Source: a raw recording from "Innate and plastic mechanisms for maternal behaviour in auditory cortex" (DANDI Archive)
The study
Mouse pups away from the nest emit ultrasonic distress calls, and virgin females can learn to retrieve them while co-housed with a mother and litter. The authors imaged calcium in excitatory or inhibitory auditory cortex neurons of female mice during tones, pup calls and tempo-morphed calls, to ask how much sensitivity to calls is innate and how experience and oxytocin shape it.

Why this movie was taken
It is a baseline recording from a pup-naive virgin (C57BL/6), before co-housing; the same mouse was also imaged after co-housing with slowed-call playback. Pup calls with changed inter-syllable intervals were played; sound times are not stored. The session label includes 'j3a', apparently the call used, listed as non-prototypical. In vivo two-photon imaging of a calcium indicator (type not recorded) in excitatory neurons; brighter means higher calcium. One grey panel, 58.62 s, 230 frames, about 0.26 s apart, excerpted from raw frames 330-563 of 2020. Five-frame running mean (1.3 s) and spatial smoothing blur brief events; fine flicker is photon noise. Fixed contrast; no motion or bleaching correction. Scale unknown; view may be rotated or mirrored.

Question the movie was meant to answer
Do excitatory cells in naive auditory cortex change brightness while tempo-morphed calls are played, and if so which cells and when?

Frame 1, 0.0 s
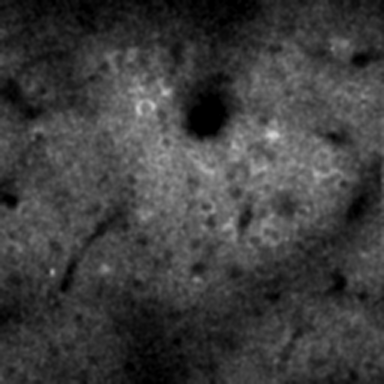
Excitatory neurons of a pup-naive female's auditory cortex sit here in a felt of their own dendrites and axons, the neuropil, which gives the diffuse glow between cells. Several somata appear as thin rings because the indicator fills the cytoplasm and is largely kept out of the nucleus; the clearest lies beside the large dark vessel. Blood carries no indicator, so that vessel, probably a penetrating one seen end-on, and the narrower curved branches appear as dark gaps that also serve as landmarks.

When such a neuron fires, voltage-gated channels admit calcium, the indicator brightens within a fraction of a second, and the signal fades as calcium is pumped out. In other auditory cortex work, sounds typically drive sparse subsets of excitatory cells, while inhibition restrains the rest. The experiment asks whether calls with altered tempo recruit such cells before any maternal experience.

For now most somata are barely brighter than the neuropil, consistent with low resting calcium and sparse firing. The bright ring and a compact bright body across the vessel could be active cells, but strong indicator expression, or unhealthy filling in the compact one, would look the same. Only a rise and decay over time can separate these.

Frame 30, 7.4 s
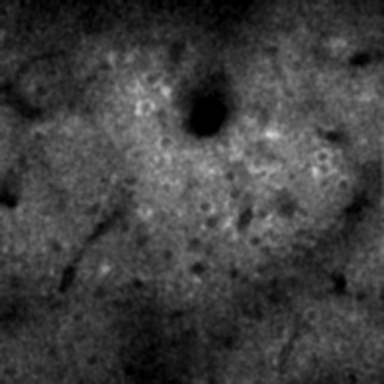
One excitatory neuron fires strongly and recovers while its neighbours stay near baseline. Its soma, just below the compact bright body, is nearly lost in the neuropil at first, is a faint ring by 0.5 s and a clear one by 1.3 s, then climbs steeply to saturate between 1.8 and 3.8 s, and is back near baseline by 4.9 s. The modest first step followed by a surge suggests a few spikes and then a burst, with calcium afterwards buffered and pumped out; averaging blurs the true onsets.

At the peak a short process, probably a proximal dendrite, lights up toward the large vessel. It dims slightly before the soma, as expected where a thin process has more membrane per volume to clear calcium, though the clipped soma hides its own early decay and a depth shift begins as both fall.

The bright ring and compact body hold steady, favouring strong expression over firing. Slightly sharper rings elsewhere may reflect small focus shifts. Without sound times, this burst could be call-evoked or spontaneous.

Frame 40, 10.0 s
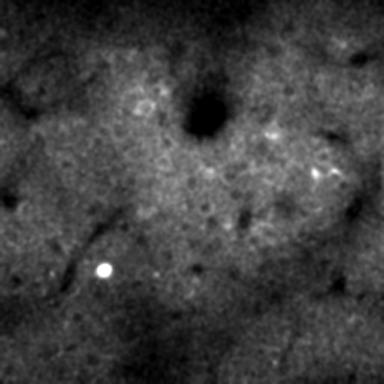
A second excitatory neuron now fires, far from the first and on the other side of the large vessel, beside the lower end of the curved vessel. Its soma stays a small, faint spot until about 9.2 s, brightens at 9.5 s and saturates by 10.0 s, probably as a burst of spikes lets calcium in. Averaging blurs the true onset, and no decay is visible yet. The soma shows as a filled disc rather than a ring, perhaps because the optical section misses the nucleus, or because clipping and blur hide it.

The first neuron stays quiet and the neuropil does not brighten with this cell, so the activity looks sparse rather than a shared surge of input. Whether a call drove it is unknown.

Beside the paired rings on the first neuron's side, two small bodies brighten mainly between 9.2 and 10.0 s, almost in step with the second neuron. The rings blur only slightly, so calcium in small processes or soma edges probably contributes, although a focus shift may add to it.

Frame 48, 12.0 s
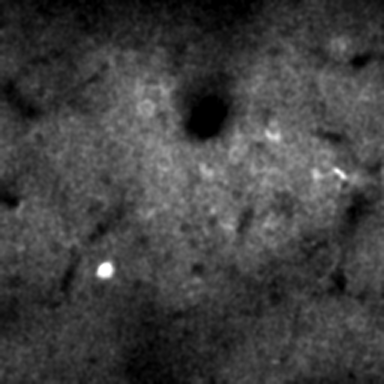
The second neuron keeps its calcium high for about 2.5 s after it began to rise, and probably fires again. Its disc shrinks by 11.0-11.3 s while the curved vessel beside it is still continuous, so that dip looks like real clearance. It then broadens from 11.8 s, which suggests new spikes, although clipping hides the true level and the tissue moves as it regrows.

The brain shifts in depth between 11.3 and 11.8 s: the curved vessel breaks into segments and the bright ring beside the large vessel fades together. Over the same seconds one of the two small bodies near the paired rings dims by 11.3 s and returns by 11.8-12.0 s as a much brighter, short oblique process. It is probably a dendrite: the shift brings more of its length into the plane, but its brightness has now twice risen and fallen with the second neuron, so calcium within it is likely. The neuropil shows no shared rise.

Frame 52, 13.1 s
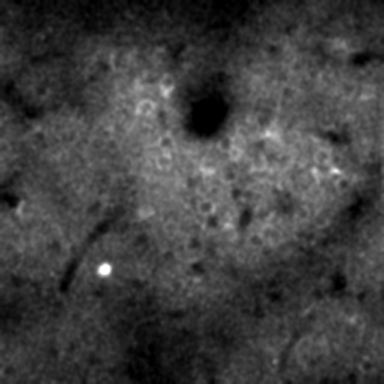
The second neuron still holds high calcium, its soma saturated about 3.6 s after it began to rise. That outlasts the first neuron's whole saturated phase. The soma stays large at 12.8 s, when the curved vessel has already rejoined into one dark course, and only then shrinks by 13.1 s. A depth shift therefore does not explain the second swelling well, and renewed spikes remain the likelier cause, with clearance just beginning.

The oblique process near the paired rings is brightest at about 12.3-12.5 s, when a fainter patch farther along its line lights up too, and it shortens to a small spot by 13.1 s. Part of this is the dendrite leaving the plane, but it falls together with the second neuron's soma, so falling calcium probably contributes. Two cells, or a cell and a dendrite, on opposite sides of the large vessel may be receiving common input, though a few seconds of agreement is limited evidence.

The compact body changes from a cup to a smaller spot, and a faint thin process appears above it, perhaps its dendrite. Dark-centred somata reappear elsewhere without brightening strongly.

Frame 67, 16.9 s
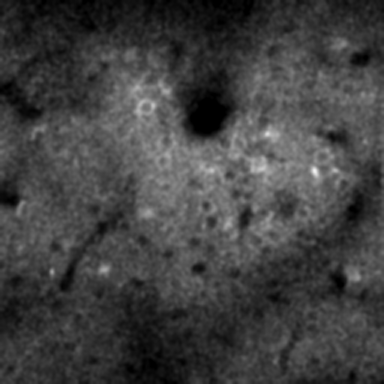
The second neuron has probably stopped its strong firing and is clearing its calcium. Its soma drops out of saturation between 13.1 and 13.8 s, then fades more slowly to a small spot just above the neuropil by 16.9 s. This fits extrusion and buffering returning calcium toward rest, with the slow tail reflecting indicator unbinding or a few late spikes. The curved vessel beside it stays largely in view, so focus loss alone is unlikely to explain the fade, which confirms a real calcium event.

As it recovers, activity moves to other cells. A soma just below the compact body brightens between 16.4 and 16.9 s; by position it is the first neuron, rising modestly so far. On the same side but far beyond it, a soma-sized patch beside a dark vessel near the edge of the view brightens from 16.4 s and is about 1.7 times its resting level by 16.9 s. The neuropil around it does not change, so it is probably another neuron firing rather than one shifting into the plane.

One small body near the paired rings also brightens from 16.4 s. Three places rising within half a second could share an input, but the neuropil shows no large surge.

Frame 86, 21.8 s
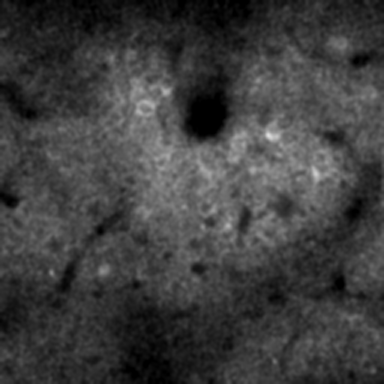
The first neuron's second event proves weak and brief, and an abutting structure then fills with calcium. The neuron's ring, pale at 16.9 s, brightens to about 40% above rest by 17.4 s and is back at its resting level by 18.2 s, far short of its first burst; this suggests few spikes. From 17.2-17.4 s a bright spot on the edge of the soma, with a short oblique process running past it on the side away from the large vessel, lights up and peaks at 18.2 s, after the ring has faded. Nearby rings stay sharp until then. Because this spot and process follow a different time course from the soma, and the process stayed dark during the first burst, they probably belong to a neighbouring cell or a passing dendrite. Both are nearly gone by 19.5 s.

The neuron beside the far dark vessel peaks at 17.2 s and has cleared by about 18 s, confirming a brief calcium event. The small body near the paired rings stays bright through 18.4 s and fades by 19 s; focus hardly changes while it is bright, so calcium is likely there too.

The second neuron remains near baseline. Several small elements active within two seconds hint at shared drive, but the neuropil glow rises by only a few percent.

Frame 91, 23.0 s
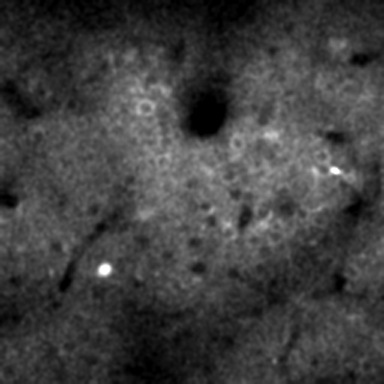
The second neuron fires strongly again, about 12.5 s after its first burst began. Its soma, beside the curved vessel, is a faint spot at 21.8 s, climbs through 22.0 and 22.3 s, and is saturated from 22.5 s with no clear decay yet, as expected if a spike train is letting calcium in faster than the cell can clear it.

A small structure beside the paired rings, on the side away from the large vessel, lights up from 22.0 s and saturates, with a thin tail pointing further away. It lies where the oblique process lit up at 10-13 s, so it is probably the same dendrite, or the edge of an out-of-plane soma, filling with calcium. The curved vessel and rings sharpen mainly from 22.8 s, after both rises are under way, so a depth shift is unlikely to explain them.

This is the third time the structure has brightened with the second neuron, after about 10 and 12 s. They are too far apart for light from one to spill into the other, so shared input, perhaps a call, is more plausible than before, although averaging blurs the onsets. The first neuron stays quiet and the neuropil shows no shared surge, so recruitment remains sparse.

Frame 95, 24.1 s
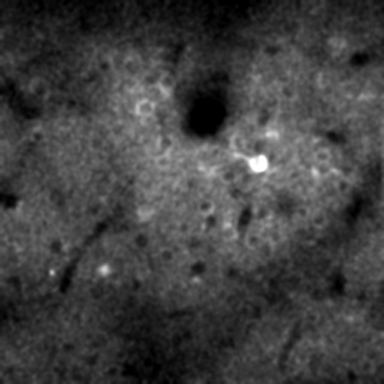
The first neuron fires strongly again as the second clears its calcium. Its soma, below the compact body, is a faint ring at 23.3 s, a clear ring at 23.6 s and saturated by 24.1 s. A process toward the large vessel lights up from 23.8 s, on the same side as in the first burst, supporting a proximal dendrite of this cell. This third event begins only about 7 s after the weak second one, against about 16 s between the first two, so one regularly spaced trigger is not obvious.

The second neuron leaves saturation by 23.6 s and is dim by 24.1 s, far sooner than after its first burst, probably because it fired fewer spikes. The tailed structure beside the paired rings fades alongside it. The rings stay visible, making a true calcium fall likely and strengthening the case for shared timing, though not for a call.

A small spot across the curved vessel brightens slightly, either from calcium or focus. The neuropil shows no clear shared surge.

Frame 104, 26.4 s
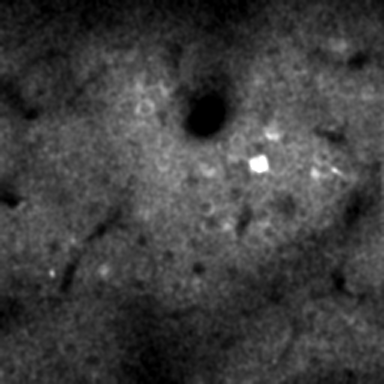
The first neuron holds its third event far longer than its first: its soma, still dark-centred at 24.1 s, saturates throughout by 24.6 s and remains so at 26.4 s. The first burst was almost cleared about 2.3 s after its peak, so this one probably involved more spikes or continued firing, though clipping could hide an early decay. The filled centre probably reflects very bright cytoplasm blurring across the nucleus.

Its proximal dendrite peaks around 24.6-24.8 s and begins to dim by 25.1-25.3 s while the paired rings are still sharp, so calcium probably starts to clear there first. Most of its fall comes at 25.6-26.1 s, as the tissue shifts in depth, and cannot be separated from that movement.

As the rings blur, the small body and the tailed dendrite beside them reappear together, much less brightly than when the dendrite fired with the second neuron. A change of depth helps reveal them. A small calcium rise may contribute, but these frames cannot separate the two. This does not undo the case for calcium in the small body at 16-18 s, when the tissue was steadier.

The second neuron stays dim and the neuropil shows no shared surge.

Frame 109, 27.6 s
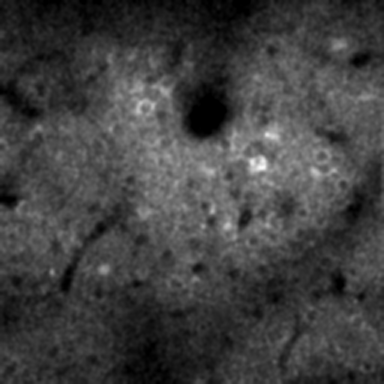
The first neuron is now clearing the calcium from its third event. Its soma is still saturated throughout at 26.6 s, the dark nuclear region begins to show again by 26.9 s, and by 27.6 s a patchy bright ring is left, still well above the neuropil. Firing has probably slowed or stopped, leaving pumps and buffers to outpace calcium entry. The brain shifts in depth from about 26.9 s, sharpening the paired rings and many dim, dark-centred somata. However, this soma was saturated at 24.6 s with those rings also sharp, so focus alone is unlikely to explain the fall. Its proximal dendrite does not brighten again as the rings return, while the soma is still partly saturated, supporting earlier calcium clearance there.

The tailed dendrite fades as the rings sharpen, from leaving the plane, falling calcium, or both. The spot across the curved vessel dims mainly after 27.1 s; calcium or focus could explain it. The second neuron stays dim and no new cell clearly joins, so recruitment remains sparse.

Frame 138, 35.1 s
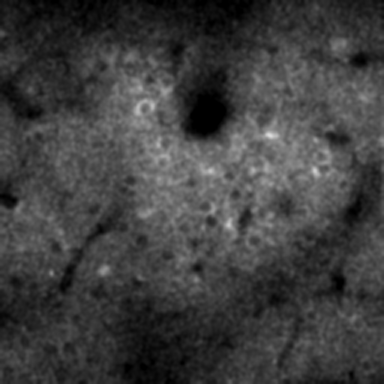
The first neuron finishes clearing its third event, and the imaged population then stays quiet. Its patchy bright ring at 27.6 s is only slightly above the neuropil by 28.9 s and blends into it by 30.2 s. The paired rings are still visible at both times, so pumps and buffers returning calcium to rest explain the loss better than a focus shift. The whole event lasted about 6 s from its first rise, and the quick final fall suggests that prolonged firing, rather than unusually slow clearance, kept the soma bright.

No further burst follows in either neuron through 35.1 s: the second remains a faint disc beside the curved vessel. The spot across that vessel brightens slightly around 30-31 s and fades; it flickers like this whenever the tissue moves, so focus is the simpler reading. The neuropil shows no shared surge. Pauses nearly this long occurred between earlier events, so this one cannot tell us whether calls had stopped or simply failed to drive these cells.

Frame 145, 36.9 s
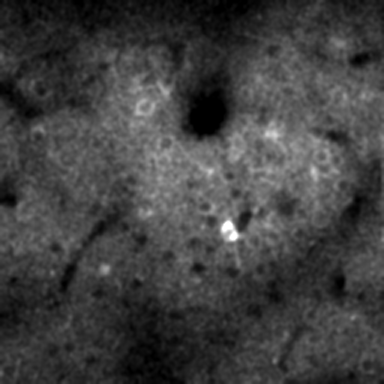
A third excitatory neuron now fires strongly, next to the small dark vessel on the first neuron's side, while the first two stay quiet. Its soma is only a pale patch through 35.8 s, brightens by 36.3 s and saturates by 36.6 s, with no decay by 36.9 s, so a burst of spikes is probably letting in calcium faster than it can be cleared. A dim line splits the signal into two lobes, perhaps a nucleus that largely excludes indicator, though two touching cells are possible. A thin process, probably a dendrite, appears from its side away from the large vessel by 36.6 s.

Dark-centred somata sharpen around 36.3-36.6 s, so a depth shift may help reveal the process, but the other somata brighten far less.

The small body near the paired rings brightens from 35.3 s and fades by 36.6 s. One ring stays visible throughout, leaving room for calcium, but it dims as the tissue shifts. Activity remains sparse, without a shared neuropil surge.

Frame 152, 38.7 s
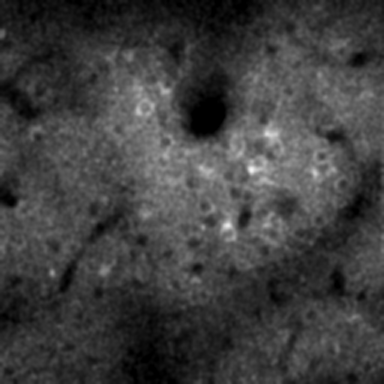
The third neuron clears its calcium as the first begins to fire again. The third soma stays saturated through 37.4 s, begins to dim by 37.9 s, and by 38.7 s is a dark-centred ring under a brighter cap. That ring favours one cell with an indicator-poor nucleus over two touching cells, though the cap could be a neighbour or dendrite base. Its thin process is gone by about 37.9-38.1 s, through clearance or focus.

Below the compact body, a bright spot on the edge of the first neuron's soma appears at 38.1 s and grows by 38.4 s, with a faint oblique process running past it, while the soma itself is still dark. This is the abutting structure that lit up at 17-18 s, again on its own time course. The first neuron's own ring brightens only at 38.7 s, and no decay is visible yet. Focus changes little across these frames, so calcium is the likelier cause of both. An input shared by the structure and the soma is possible, but so is chance.

The first neuron's events now begin about 16, 7 and 15 s apart. One trigger every 7 s or so with failures would fit, though four events prove little. The neuropil shows no large shared surge.

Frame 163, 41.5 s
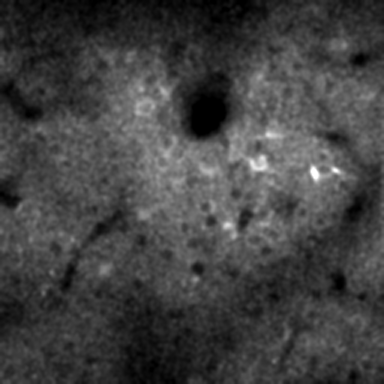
The first neuron completes its fourth event, a strong burst, confirming that its rise at 38.7 s was calcium. Its soma is saturated throughout by 39.2 s, with the proximal dendrite toward the large vessel lit along its length. That dendrite dims sharply at 40.2-40.4 s while the paired rings stay visible and the soma is still saturated, the clearest sign so far of faster clearance there. The soma is notched at 41.0 s and a dimmer ring by 41.5 s, so its calcium is falling as well.

The third neuron brightens again meanwhile: its cap and ring rise from 39.2 s, peak at about 40.2 s and fade by 41.0 s, with no change in its surroundings. A few more spikes probably re-entered it while the first neuron was firing.

As both recover, the small body near the paired rings brightens from 40.4 s and saturates by 41.5 s. The tailed dendrite across the lower ring, last brightly lit with the second neuron at 22-23 s, joins it by 41.5 s. Such intensity suggests calcium, though focus may contribute. The second neuron stays dim this time, so its tie to the tailed dendrite is not fixed.

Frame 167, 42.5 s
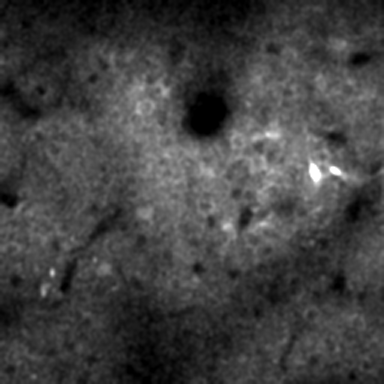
Two structures flanking the lower of the paired rings now carry high calcium together while the first neuron finishes clearing its fourth event. The small body and the tailed structure are already saturated at 41.5 s, enlarge by 41.7-42.0 s and hold without decay. A thin process lights up from the small body's upper pole by 42.0 s, and the tail on its partner lengthens away from the large vessel. Those processes suggest dendrites or edges of out-of-plane somata filling with calcium during a burst. They could belong to one neuron or two; the ring between them stays dim, so it is probably not firing. When the tissue lay at a similar depth near 26-27 s both were far dimmer, so focus alone does not explain this.

The first neuron's cup is faint by 42.0 s and nearly lost by 42.5 s, though nearby dark-centred somata are sharp, so its calcium has fallen.

Two spots across the curved vessel brighten from 41.7 s, possibly small processes, but the vessel breaks up as the tissue shifts, leaving calcium unproven. The second neuron stays dim, and the neuropil shows no large shared surge.

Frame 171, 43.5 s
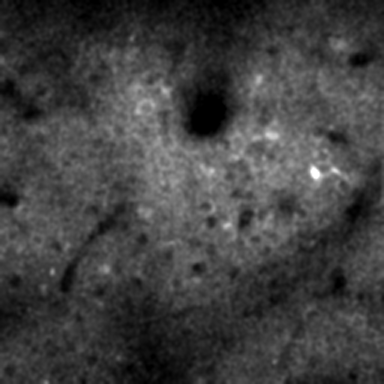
The two structures flanking the lower ring are beginning to clear their calcium, the tailed one faster than its partner. The tailed structure is still saturated at 42.7 s, then narrows and by 43.5 s is a thin, dimmer streak running into its tail. The small body loses the process at its upper pole by about 43.0 s and shrinks, but its core stays saturated, so calcium there remains high or is falling behind the clipping. Faster clearance would fit a thin dendrite beside a bulkier dendrite or soma edge. However, the brain also shifts in depth, rejoining the curved vessel, so some of the narrowing is probably focus. A faint bridge along the ring's lower edge links the two, which leaves one shared neuron possible.

The two spots across the curved vessel fade as it rejoins, making focus their likelier cause. A spot beside the large vessel brightens slightly from 43.0 s, too weakly to call a response. The three neurons seen firing earlier show no new burst, and the neuropil shows no shared surge.

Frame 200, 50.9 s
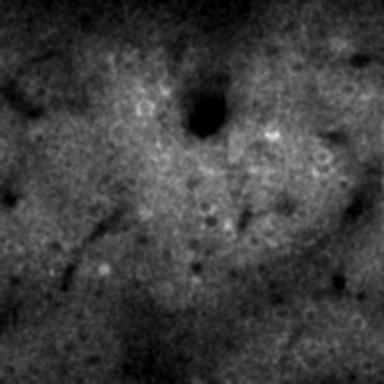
The two structures flanking the lower ring clear their calcium, fire once more weakly, and the first neuron then makes another small rise. The small body leaves saturation and the tailed structure is dim by 44.5-44.8 s, although the rings sharpen then, so part of the drop is focus. Both brighten again together from 45.6 s and fade by 47.1 s while the rings stay sharp, which makes a smaller second calcium rise probable. Their repeated pairing fits dendrites of one neuron, or shared input to two. When the rings blur at 48.4 s, only the small body returns, and depth may explain part of that.

Below the compact body, the first neuron's ring brightens from 47.4 s to about 25% above rest at 48 s and fades by 48.9 s. Similar depth shifts at 12 and 36 s did not reveal it, so a few spikes are likelier than focus. The spot abutting its edge, with its oblique process, then lights up at 49.0-49.7 s, following the soma by about a second as it did at 17-18 s. Either a neighbour is driven slightly later or the order is coincidence.

The second neuron stays a faint disc. A pale patch beside the large vessel is probably a cell or dendrite shifting into the plane. Sparse firing with long pauses fits either failed call responses or spontaneous activity.

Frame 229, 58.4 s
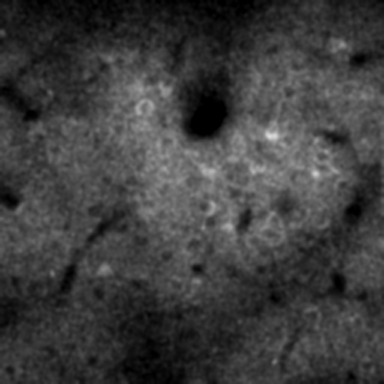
The imaged excitatory neurons fall back to sparse or no detectable spiking, and no soma shows a burst's steep rise and decay. Below the compact body, the first neuron stays near the neuropil, about 10 s after its last small rise near 48 s and 20 s after its last strong burst. Its events, weak and strong, have been unevenly spaced at roughly 16, 7, 15 and 9 s, so a regular trigger has little support. The second neuron's disc fades slightly, and the third shows no new burst.

The pale patch beside the large vessel resolves into a dark-centred outline by 53.5 s and again at 58.4 s, supporting a soma shifting through the plane. A crescent of cytoplasm beside another dark-centred profile near the small vessel sharpens from 54.8 s but stays modest, so focus is likelier than firing. Around 58 s the tissue moves to nearly the same depth as at 12 s, yet the second neuron and the tailed dendrite stay dim, which confirms that their earlier brightness was calcium.

Over the minute, three somata fire strongly, a fourth beside the far dark vessel brightens briefly at 17 s, and the neuropil glow never changes by more than a few percent. This shows sparse activity before maternal experience, but without sound times it cannot be assigned to calls.

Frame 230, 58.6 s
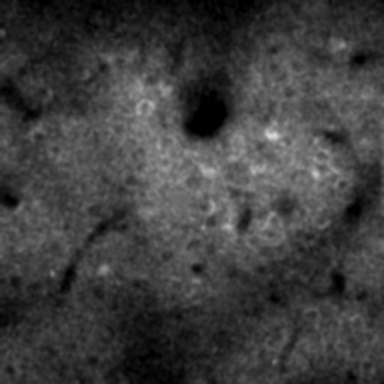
The excitatory neurons stay quiet in this last quarter second, with no soma starting a burst. The first neuron, below the compact body, remains blended into the neuropil, the second is still a faint disc beside the curved vessel, and the third shows no new rise. The thin process above the compact body and the crescent of cytoplasm near the small vessel soften together, which fits a slight depth shift better than calcium falling in both at once. Because each frame averages 1.3 s, a burst beginning just now could still be hidden.

The compact body and the bright ring end the minute about as bright as they began, changing mainly when the tissue moves. That still favours strong indicator expression, or unhealthy filling in the compact body, over firing.

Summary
Excitatory auditory cortex neurons in this pup-naive female rest at low calcium and fire sparsely. Spikes admit calcium through voltage-gated channels and the indicator brightens; pumps and buffers then return it toward rest. Three somata fire strongly. The first, below the compact body, bursts from about 1.5, 23.3 and 38.7 s, with weak rises at 16.6-17.7 and 47.4-48.6 s. Its third event lasts about 6 s and saturates for about 3.5 s, against 2 s in the first, probably reflecting more spikes. The second, beside the curved vessel, is bright from 9.5 to about 13.8 s in two humps and again at 22-24 s. The third, beside a small vessel, rises at 36.3 s, fades from 37.9 s and makes a smaller rise at 40.2 s. A fourth soma-sized patch, beside a far vessel, brightens briefly at 16.4-17.7 s. Two structures flanking the lower paired ring, probably dendrites or soma edges, saturate together near 41.5 s and brighten again at 46 s. After about 50 s nothing clearly fires. The neuropil glow varies by only about 4%; in another baseline recording of this mouse, shared surges reach about 10%. Depth shifts alter many dim rings, and averaging blurs onsets.

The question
The movie answers this partly. Some excitatory cells do change brightness in naive cortex: the first neuron (peaks at 2.6, 24.6-26.4 and 39.2 s, weakly at 17.4 and 48.1 s), the second (10.0-13.1 and 22.5-23.3 s), the third (36.6-37.4 s, weakly at 40.2 s) and the patch by the far vessel (17.2 s). The flanking structures also change, although their parent cells are unknown. Most other somata show no convincing rise. Elsewhere in awake auditory cortex, sounds strongly drive under 5% of neurons at any instant (PMC2214813), so sparse responses would look like this. But without sound times, calls cannot be shown to have driven any of it: irregular intervals fit unreliable responses or spontaneous firing equally well. Nothing here tests tempo preference or a change with experience.

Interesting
1. The first neuron supplies three strong bursts and two weak rises, with onsets about 16, 7, 15 and 9 s apart. After each weak rise, a spot abutting its soma, with its own oblique process, lights up about a second later; it also lights just before the last strong burst. It is probably a neighbour or a passing dendrite. I am confident the two have different time courses, but not of a fixed order. Sound-aligned repeats, silent trials and a single-cell fill would test this.

2. The tailed structure beside the lower ring brightens with the distant second neuron at about 10, 12 and 22-23 s, and with the small body across the ring at 42 and 46 s. The tailed structure and the second neuron also rise together in another baseline recording of this mouse. Shared input is plausible. I am fairly sure calcium is involved, because frames at matching depth leave them dim, but unsure of the parent cells. A depth stack and motion-corrected multi-plane imaging would help.

3. The first neuron's proximal dendrite dims before its soma, most clearly in the last strong burst, when it falls at 40.2 s with focus steady and the soma saturated. In the first and third events most of the fall coincides with a depth shift. This may reflect faster clearance in a thin process. I am moderately sure, since the soma clips. Fast, unclipped imaging of both compartments, with motion tracked, would test it.

